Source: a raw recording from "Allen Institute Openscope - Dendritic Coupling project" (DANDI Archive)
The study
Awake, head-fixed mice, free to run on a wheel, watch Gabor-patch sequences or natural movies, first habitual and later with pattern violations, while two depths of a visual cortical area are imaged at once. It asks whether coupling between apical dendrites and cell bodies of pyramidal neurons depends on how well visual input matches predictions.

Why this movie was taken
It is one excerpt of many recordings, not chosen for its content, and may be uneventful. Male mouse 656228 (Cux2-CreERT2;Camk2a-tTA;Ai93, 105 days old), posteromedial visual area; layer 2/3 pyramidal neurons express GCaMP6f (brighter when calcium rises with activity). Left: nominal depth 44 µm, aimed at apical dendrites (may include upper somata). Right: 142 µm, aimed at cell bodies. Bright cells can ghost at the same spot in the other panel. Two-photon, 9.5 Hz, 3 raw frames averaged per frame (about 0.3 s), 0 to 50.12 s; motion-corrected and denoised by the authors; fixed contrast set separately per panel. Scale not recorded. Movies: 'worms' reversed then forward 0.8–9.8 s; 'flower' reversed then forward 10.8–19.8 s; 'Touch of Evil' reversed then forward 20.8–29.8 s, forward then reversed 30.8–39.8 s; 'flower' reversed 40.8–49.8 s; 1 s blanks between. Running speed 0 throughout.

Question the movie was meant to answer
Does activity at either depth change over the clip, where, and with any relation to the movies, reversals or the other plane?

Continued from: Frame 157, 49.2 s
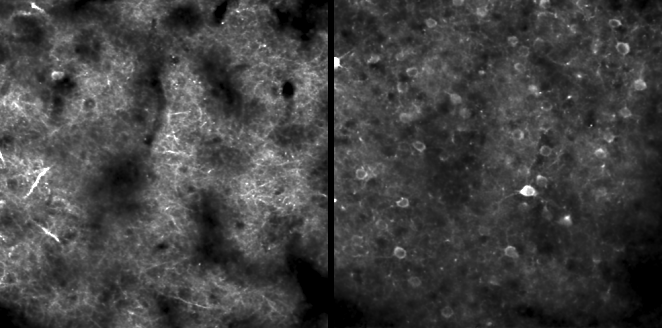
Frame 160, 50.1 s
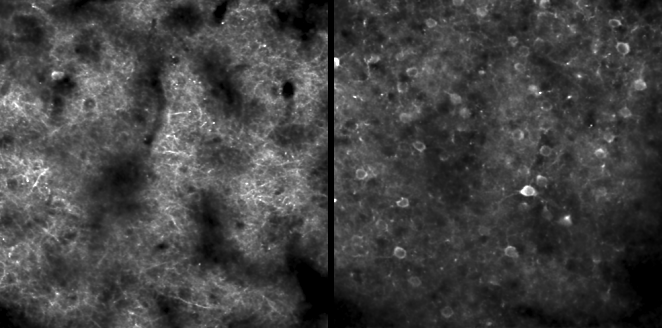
The edge neuron's burst is ending, and the shallow dendrites clear calcium branch by branch while the soma lags again. The thick diagonal dendrite and second segment are still strongly lit at 49.5 s; by 49.8 s the second has lost over half its rise, and the diagonal one thins gradually and remains faintly lit at 50.1 s. A larger load or thicker branch could explain that difference, partly masked by saturation. The soma stays largely saturated and only begins to dim clearly at 50.1 s.

Below, a small soma-like body brightens from 49.5 s, peaks at 49.8 s and declines, probably after a brief burst; it is the one that was briefly active near 1–2 s and 20.8 s. A branched neurite and nearby beads light up at 49.8 s and persist, repeating the cluster that peaked at 26.2 s. Neither has a clear shallow partner. The body's rise precedes image offset, while the neurite's is too close to assign.

Overall, activity in this clip is sparse, recurrent in individual cells and often shared across depths. Few cells take part and no onset, offset or reversal response spans the population, yet both depths are most active in the last two seconds of the movies, led by the edge soma and the long margin process.

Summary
Layer 2/3 pyramidal neurons receive input along apical tufts near the pia and fire from deeper somata. Back-propagating spikes and dendritic events can load both with calcium, which GCaMP6f reports. In this still mouse, activity was sparse but recurrent in a few cells. One deep neuron was recovering from a burst at 0–1.6 s and fired again at 9.8 and 29.6 s, each time with the same widely scattered shallow segments, probably its extensive tuft. A second neuron filled its soma and dendrites at 8.5–8.8 s. A shallow tuft and a short deep process fired as a unit at 4.1, 13.2, 26.2–26.5 (weakly) and 33.7 s without a clear soma. A soma cut by the field edge and a thick shallow dendrite were active together at 3.8, 8.8, 19.2, 20.8, 29.0, 40.7 and 49.2 s, but each was also active alone. Dendrites usually cleared calcium before somata, consistent with their higher surface-to-volume ratio, although saturation hid part of somatic decay. By 50.1 s most cells were near baseline.

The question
The movie answers this partly. Activity clearly changes at both depths, in individual somata and dendritic groups rather than across either population. The planes are related: recurrent soma-tuft pairings brighten together, though no connection was traced. The coupling is not fixed: the edge soma rose without the thick dendrite at 22.7 and 39.4 s, and the dendrite without the soma at 7.9, 27.1 and 47.6 s. No population response followed movie onset, offset or presumed reversals (near 15.3, 25.3 and 35.3 s). There is, however, a relation to movie timing: the edge soma and a long shallow process at another margin fired about 8 s after onset in all five presentations, and both depths were most active in the last two seconds of the movies. The direction and title differed, so a shared scene is unlikely. Five repeats cannot separate timing within the movie from an intrinsic rhythm near 10 s, and prediction-dependent coupling was not tested.

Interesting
1. The edge soma and the margin process recur at nearly 10 s intervals (about 8.8, 19, 29, 39 and 49 s), with the margin process usually leading slightly. The regularity is clear in this clip; three other recordings, including two from the same mouse, gave no consistent late-movie pattern. Its cause is unknown: elapsed time or expectation of the movie's end, arousal, or an intrinsic slow rhythm. Varying movie length and blank duration, with pupil tracking, would separate these.

2. The thick dendrite and the edge soma dissociate in both directions. In layer 5 cells of visual cortex about 40% of somatic events attenuate before the tuft, whereas almost all tuft events are seen at the soma (PMC6974354). Tuft events without the soma therefore suggest either unusually isolated dendritic spikes or a different parent; small deep spots follow the dendrite more closely than the edge soma does. Confidence in the dissociation is high, in its cause low. Recentre the field, trace the cell in a z-stack and image both compartments faster.

3. One deep soma stayed bright throughout while its neighbours fired and recovered. It modulated only modestly (10.7 and 49.2 s), so high indicator content, sustained calcium or poor cell health are all possible. Its persistence is certain, its cause is not. Cell-attached recording, a calcium-independent marker and re-imaging on later days would help.

